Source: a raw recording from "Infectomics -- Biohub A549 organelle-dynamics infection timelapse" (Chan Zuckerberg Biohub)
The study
The archive films live A549 human lung adenocarcinoma cells carrying fluorescent reporters, in 3D over time, on Mantis, a correlative label-free and light-sheet microscope, to follow organelles with and without flavivirus infection. With this marker there are 45 dengue fields (five wells) and 9 uninfected fields (one well).

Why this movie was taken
It is one field of well A4, given dengue virus at MOI 5, and was not chosen for what it shows. Left panel: fluorescence, green = TOMM20 (mitochondria), magenta = pAL40 (viral infection reporter). From general knowledge, not the record, such sensors are anchored in the endoplasmic reticulum and enter the nucleus once the viral protease cuts them. Right panel: label-free phase of the same field, one plane. There are 67 frames, 30 min apart, from 4 to 37 h after infection (taking the archive's hours post perturbation as the first frame); 0.227 µm per pixel. Fluorescence is a projection that may not span the cells' whole depth, shown at gamma 0.7 with fixed contrast; the brightest parts can saturate. Bleaching, drift and focus are uncorrected. Fields of one well can overlap, so they are not independent replicates.

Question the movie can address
Do the infection reporter, the mitochondria and the cells' appearance change over this period, and if so when and in which cells?

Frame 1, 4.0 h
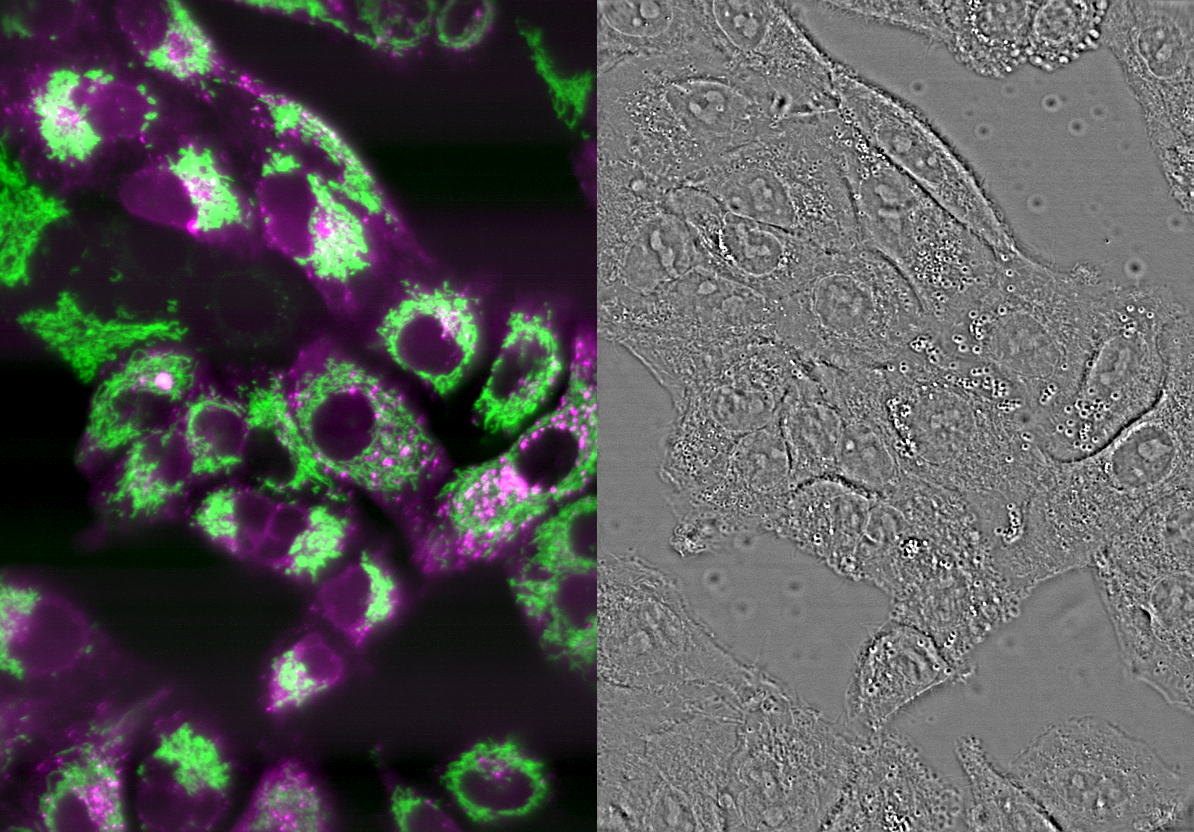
These A549 cells, an epithelial line from human lung adenocarcinoma, are at the start of a possible dengue infection. From other work, dengue enters by endocytosis, its RNA is translated at the endoplasmic reticulum (ER), and the NS2B-3 protease cuts the viral polyprotein while ER membranes are remodelled into replication sites. An ER-anchored sensor cut by that protease should release its fluorescent part into the nucleus, so a nucleus brightening relative to its cytoplasm would mark productive infection. TOMM20, in the mitochondrial outer membrane, shows whether the mitochondrial network changes alongside.

At 4 h no nucleus is clearly filled with reporter. pAL40 forms a cytoplasmic haze that outlines many nuclei as a thin rim, as expected if it sits in the ER and nuclear envelope, plus puncta and juxtanuclear clusters in some cells that may be endolysosomal or Golgi-associated. Several nuclei carry a faint haze, as uninfected nuclei also do at this time. Expression of both markers varies widely, and a few cells are almost dark, so each cell must be judged against itself.

Mitochondria already differ between cells, ringing the nucleus as threads in some and packed to one side in others; this early, that is probably baseline variation. In phase, the cells are spread and attached, with intact nuclei and nucleoli, and some hold refractile droplets, probably lipid.

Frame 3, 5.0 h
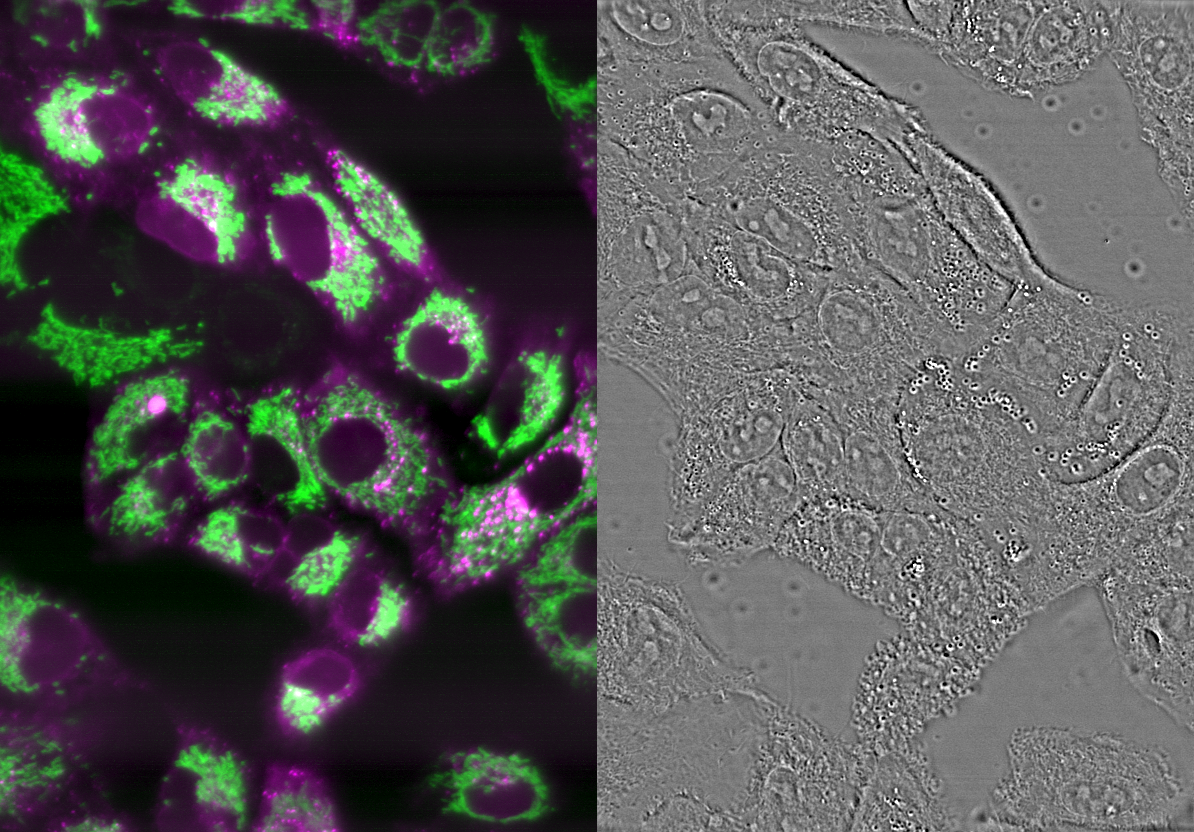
The cells are still in the pre-readout phase: they crawl and rearrange their organelles, but no nucleus clearly gains pAL40 relative to its own cytoplasm. I should qualify my earlier reading. In several cells, the nucleus already held smooth, sharply bounded pAL40 signal, at least as bright as the thin cytoplasm beside it, so some reporter is probably nuclear at baseline. Only a further rise would suggest protease cleavage.

Mitochondria repolarise within this hour. One cell's perinuclear ring becomes a one-sided crescent, and two cells bordering the gap carry their networks along the free edge as they migrate. Mitochondrial asymmetry alone is therefore a poor sign of infection here.

In the large central cell, pAL40 puncta become more concentrated beside the nucleus, perhaps endolysosomes drawn inward along microtubules, although a focus change could contribute. Refractile droplets instead form an arc farther out around the nucleus, so they are probably a different compartment from the puncta.

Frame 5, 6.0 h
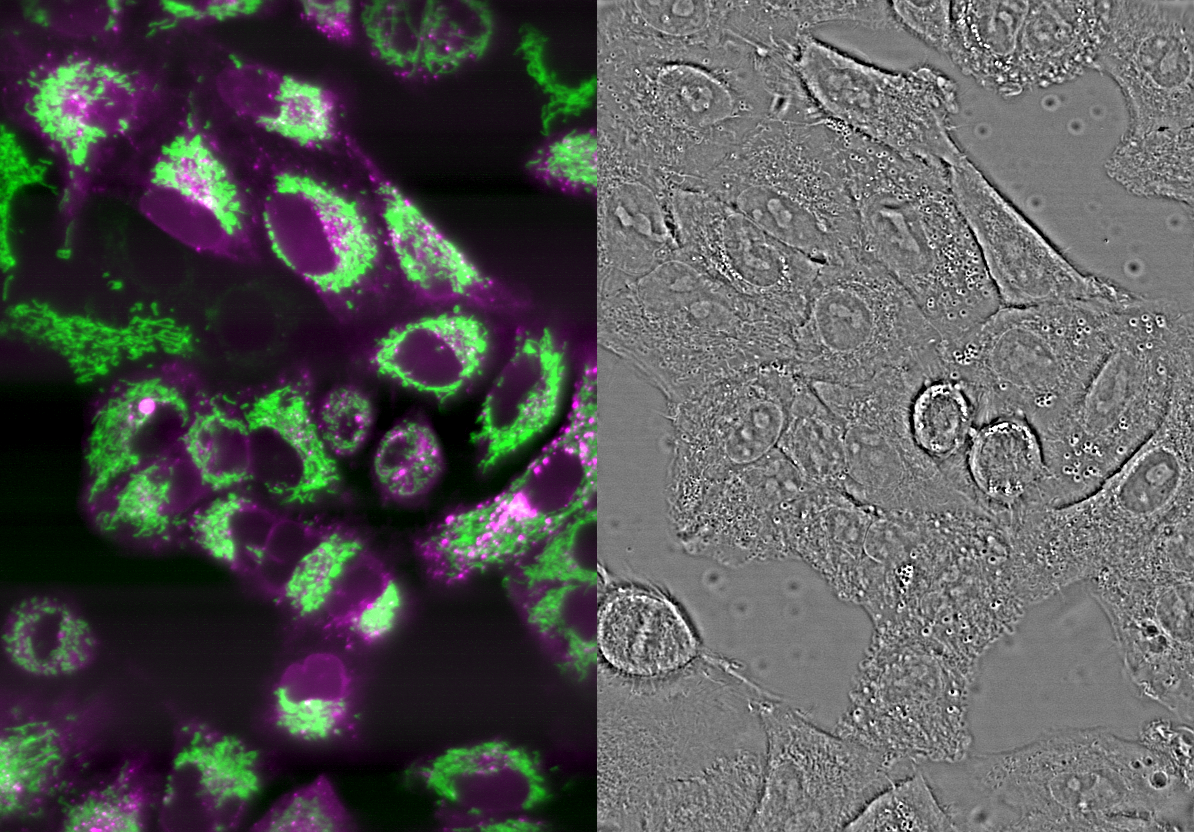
Two cells enter mitosis, so the cell cycle is still running at this stage. The large central cell, spread at 5.0 h, is a sphere on retraction fibres by 5.5 h and two rounded daughters by 6.0 h. Its mitochondria change from a perinuclear network to short pieces scattered around a clear centre, probably the spindle and chromosomes. From other work, CDK1-driven DRP1 activity fragments mitochondria in mitosis. Both daughters inherit TOMM20-labelled mitochondria and pAL40 puncta. A cell beside the lower gap then rounds up as well, and the phase band across its middle is probably a metaphase plate.

The central cell's nucleus was darker in pAL40 than its own cytoplasm before it rounded, at roughly half the brightness, so it held no filled nuclear pool to lose. In mitosis its puncta scatter and the clear centre stays dark, as expected if the reporter is still membrane-bound and kept off the chromosomes. I had linked the inward gathering of puncta in this cell to endolysosomal transport; preparation for division is another possible cause.

Non-dividing cells show no clear nuclear pAL40 gain, so there is still no sign of protease activity.

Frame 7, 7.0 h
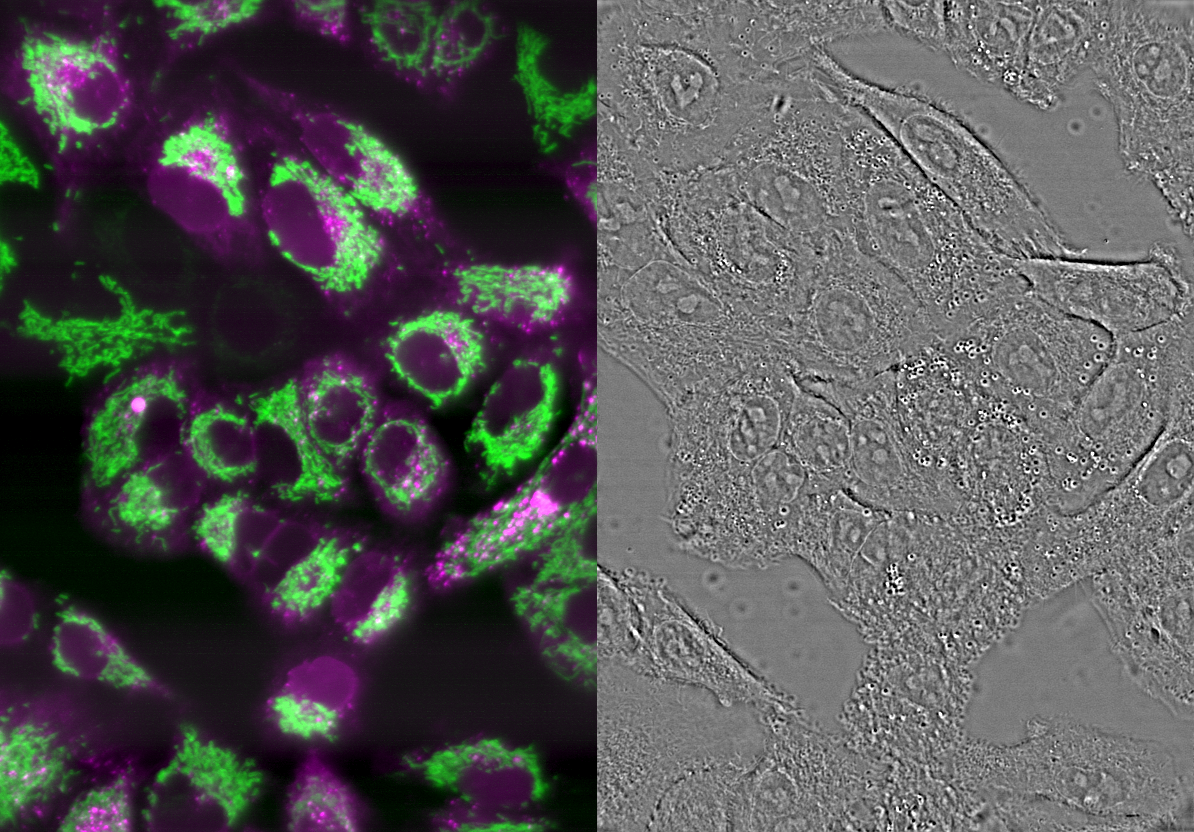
Both mitoses finish, and the daughters return to interphase architecture. By 6.5 h the central pair has flattened and the rounded cell beside the lower gap has split in two, which supports the metaphase-plate reading. By 7.0 h its daughters are elongated and attached. In both pairs, the short scattered mitochondria give way to threads ringing the new nuclei, as expected if fusion resumes and microtubules re-form after mitotic exit. The central daughters keep pAL40 puncta beside their nuclei, and refractile droplets become conspicuous around them as they spread. A cell at the lower edge contracts and blebs at 6.5 h and is flat again by 7.0 h; it may also be dividing, but too little is in view to tell.

The new central nuclei carry only a faint haze, which cytoplasm above and below them could supply, so no filled nucleus forms after this division.

Two migrating cells slide along the upper free edge. The leader turns, and its mitochondrial threads realign with its new axis. In the bridge between the lower gaps, one nucleus becomes rounder and about a fifth brighter in pAL40 than at 6.0 h, while its cytoplasm does not brighten. This could be the first released reporter, but one small step is not yet evidence of protease activity.

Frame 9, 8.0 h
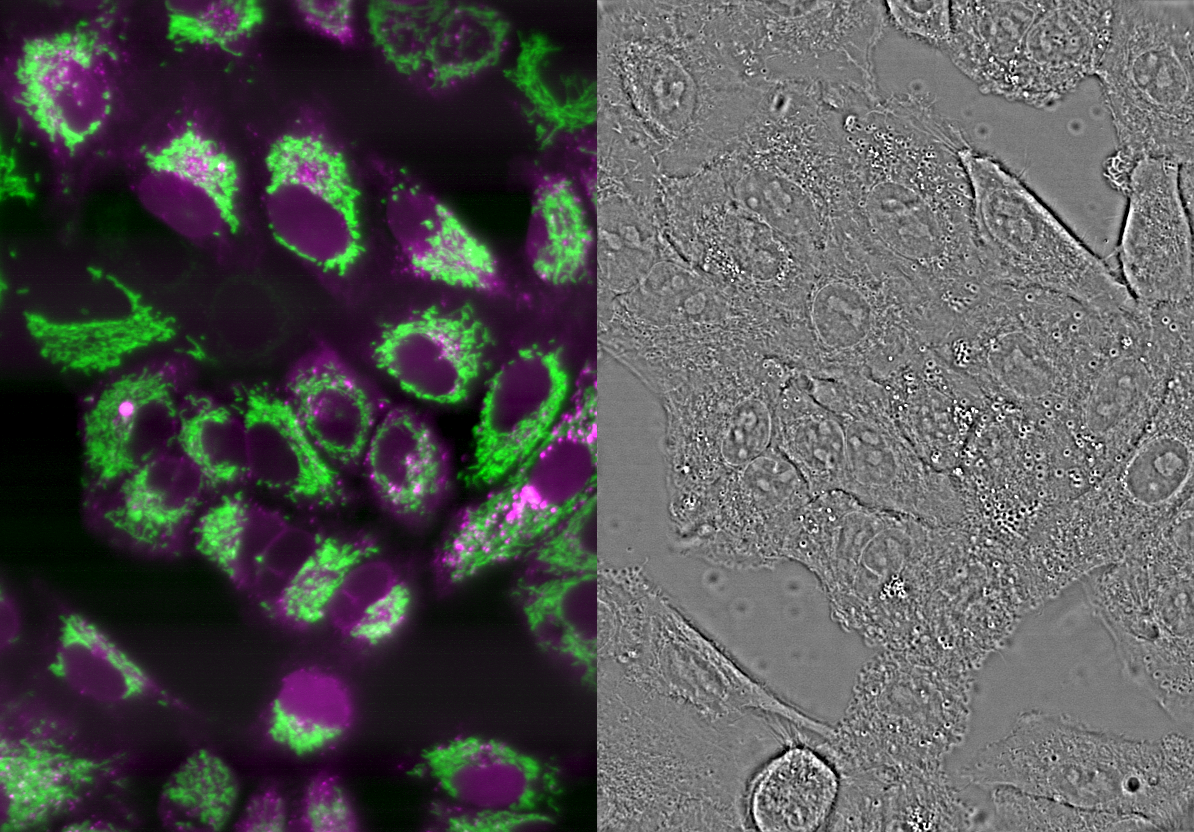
Nuclear pAL40 starts to rise in two nondividing cells, the first change that fits viral protease activity. The bridge cell's rounded nucleus is about a third brighter than at 7.0 h, and the nucleus of a cell right of the lower gaps is about two thirds brighter, while neither cytoplasm gains in step. Uninfected nuclei in the same experiment stay about as dim as their cytoplasm or dimmer. In a similar ER-anchored dengue sensor, reporter also begins entering nuclei about 8 h after infection (PMC9640912). Rounding could still concentrate some of the bridge cell's signal.

A third cell divides during this hour: the cell in the sheet below the lower-left gap is still flat at 7.5 h, but by 8.0 h is a phase-bright sphere. Its mitochondria contract from a spread network into a compact mass of short pieces, and it shows no distinct pAL40-filled nucleus, consistent with mitotic entry. No division is visible yet.

Along the upper gap, the leading cell turns again and its mitochondria realign with its new long axis. The follower advances with most of its mitochondria ahead of the nucleus. In a neighbouring spread cell, the mitochondria and juxtanuclear pAL40 cluster shift together from the nucleus's side to one end. This suggests both are organised by microtubules around a repositioning centrosome, without requiring infection.

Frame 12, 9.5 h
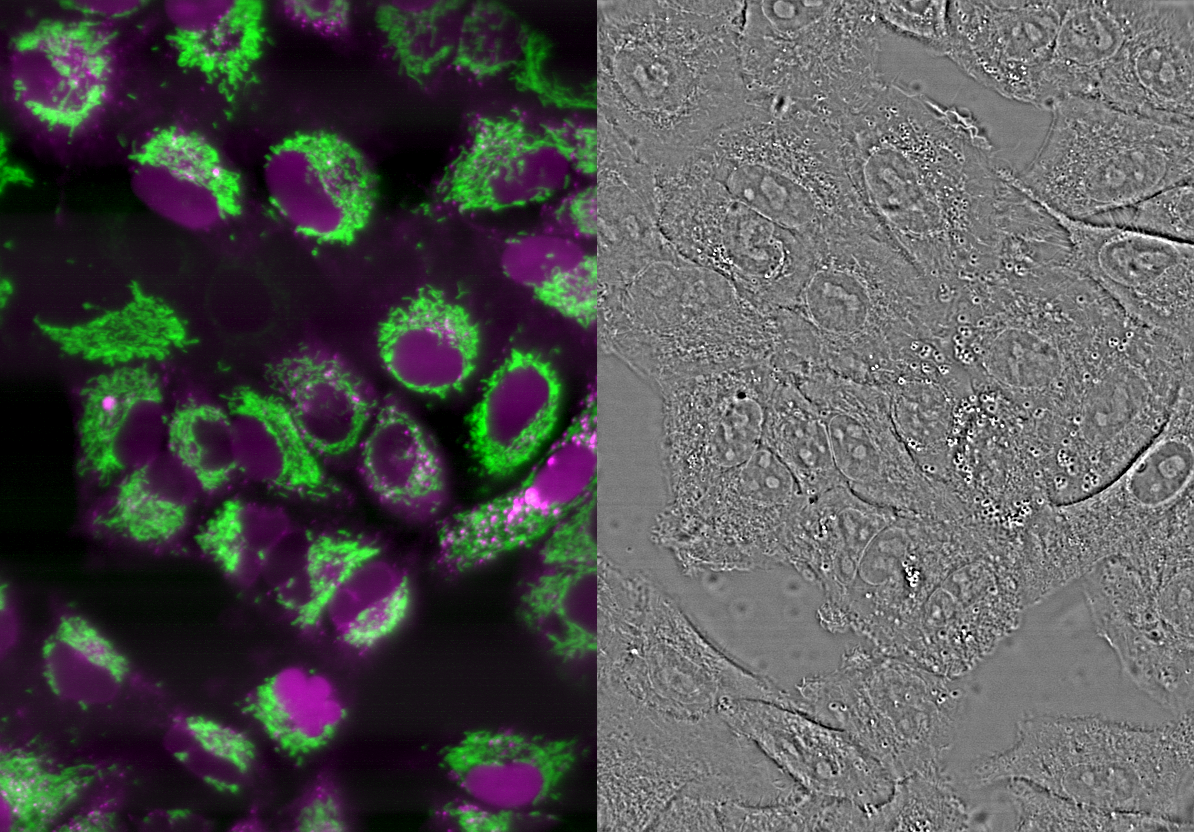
Nuclear pAL40 now climbs in several nondividing cells, as expected if viral protease is releasing the sensor. The bridge cell leads: its nucleus is half as bright again as at 8.0 h and the brightest of those followed. The cell right of the lower gaps and two neighbours right of centre follow, each gaining roughly 50 to 70% between 8.0 and 9.5 h. The gain is present between the mitochondria, so mitochondria moving aside do not explain it. The daughters of the central division stay dim in the nucleus, and uninfected nuclei stay dim over the same hours, so uniform brightening is unlikely.

The bridge cell's nucleus becomes lobed by 9.5 h, as its mitochondria spread from a cap to surround it. The cause of the lobing is unclear.

The third mitosis has finished: the sphere has split by 8.5 h, and the daughter fully in view then flattens, its mitochondria flanking a new nucleus. Along the upper gap, migrating cells spread and narrow the opening, mitochondria fanning out with them. Refractile droplets gather around one central daughter's nucleus, probably by transport.

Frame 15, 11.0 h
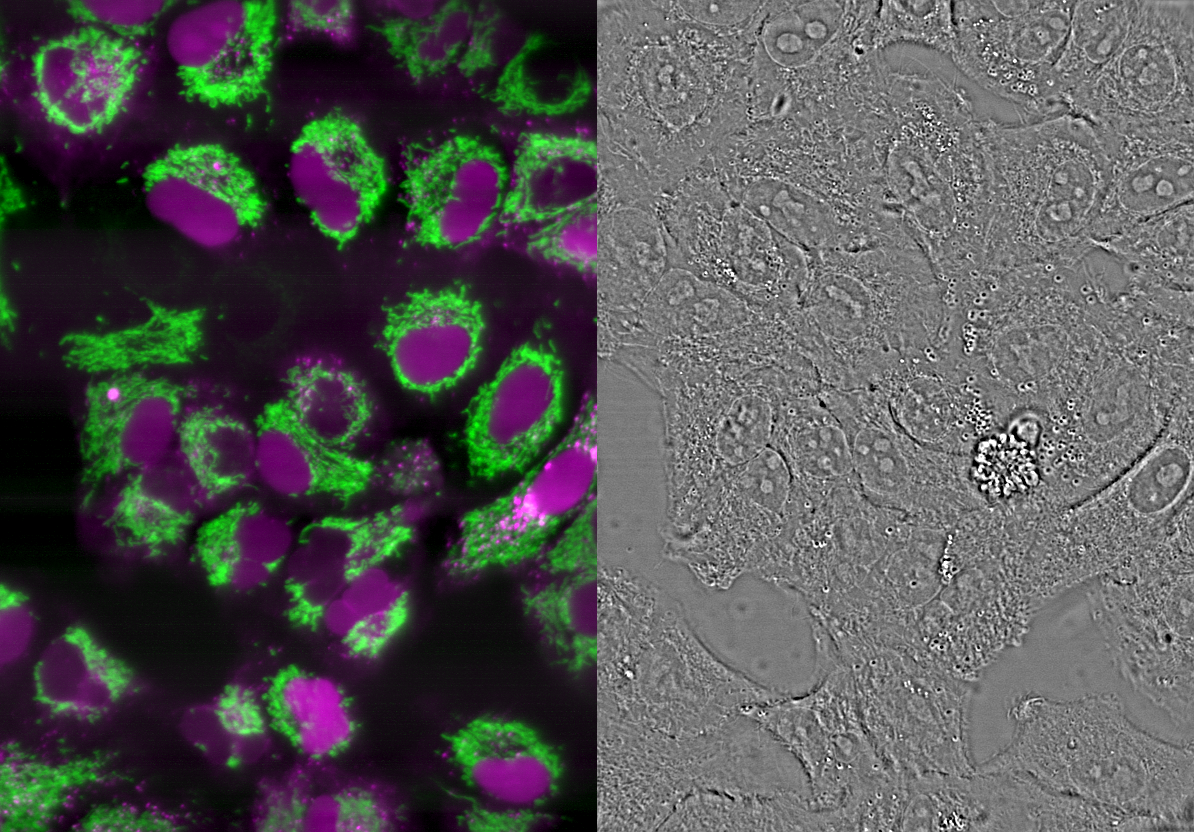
One daughter of the central division dies, probably by apoptosis. At 9.5 h it is attached, with mitochondria ringing its nucleus. By 10.0 h it has collapsed into a refractile, blebbed mass with clumped mitochondria, and at 11.0 h it is still a blebbed cluster, its TOMM20 faded and scattered pAL40 puncta left. Its nucleus was dim in pAL40 beforehand and its sister survives, still dim, so this death had no visible reporter activation before it. A mitotic defect, light stress or infection below the sensor's threshold could each explain it. The droplet gathering I put down to transport may instead have been early shrinkage.

The nuclear pAL40 rise continues in the two neighbours right of centre, by a further 30 to 50% since 9.5 h, and both keep dense mitochondrial networks. More nuclei join, including one below the upper gap, two in the left-central cluster and the large upper-left cell, whose nucleus gains about 60%. The signal rises between mitochondria as well as where they have moved off, and uninfected nuclei stay dim, so release by viral protease is the best reading, although nothing here shows the protease itself.

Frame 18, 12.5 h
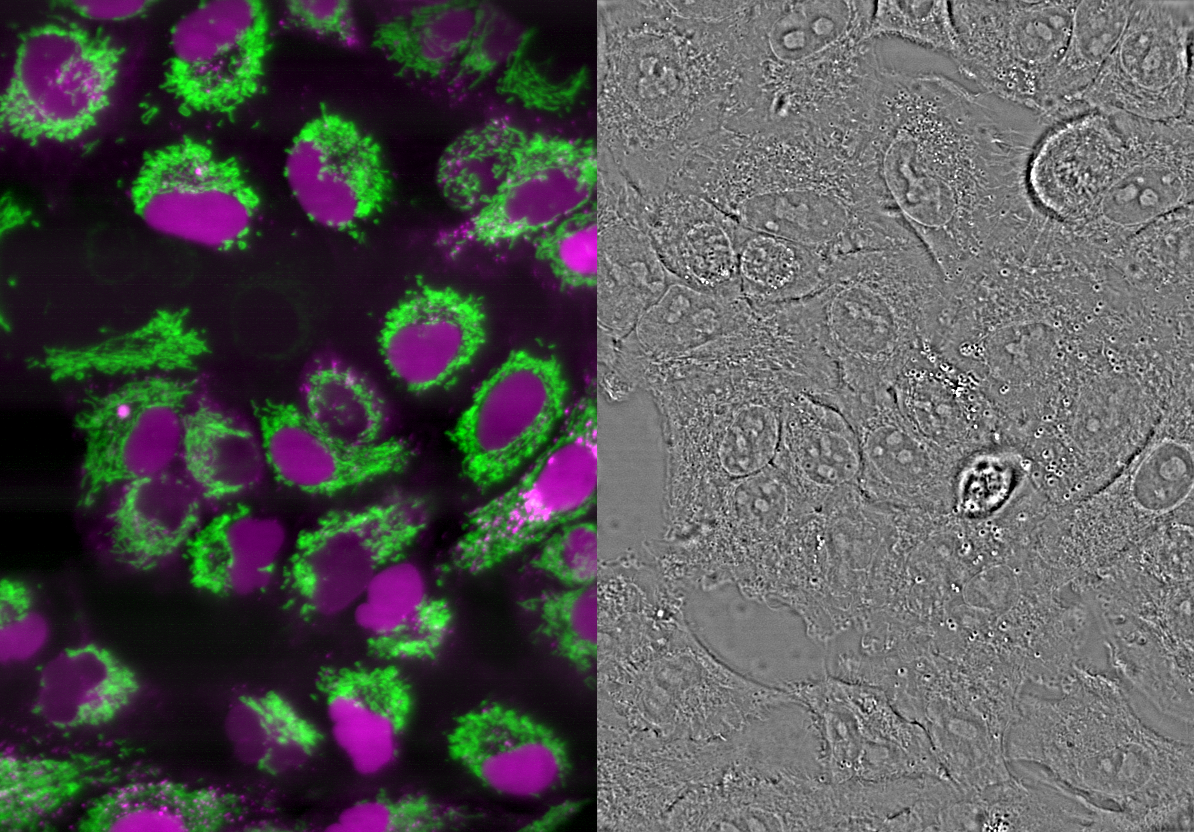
Division continues alongside rising nuclear pAL40. In the upper-left sheet, an almost unlabelled cell rounds by 11.5 h, splits by 12.0 h and begins flattening by 12.5 h. Below the upper gap, a cell whose nucleus was still filled with pAL40 at 12.0 h is a sphere by 12.5 h: the filled nucleus is gone and short mitochondria surround a clear centre, consistent with envelope breakdown. Released reporter therefore did not stop this cell entering mitosis.

The strongest gain is in the large upper-left cell, whose nucleus is about 70% brighter than at 11.0 h; the nuclei right of centre are levelling off. The lobed nucleus beside the left lower gap also brightens, where retreating mitochondria expose it and may add to the gain. The bridge cell's nucleus stays bright and lobed as mitochondria shift to one side. Uninfected nuclei show no such rise, which favours protease cleavage started at different times in different cells.

The dead daughter loses its remaining TOMM20 and pAL40 and shrinks to a compact remnant, while its sister stays intact and dim. Spreading cells nearly close the right lower gap.

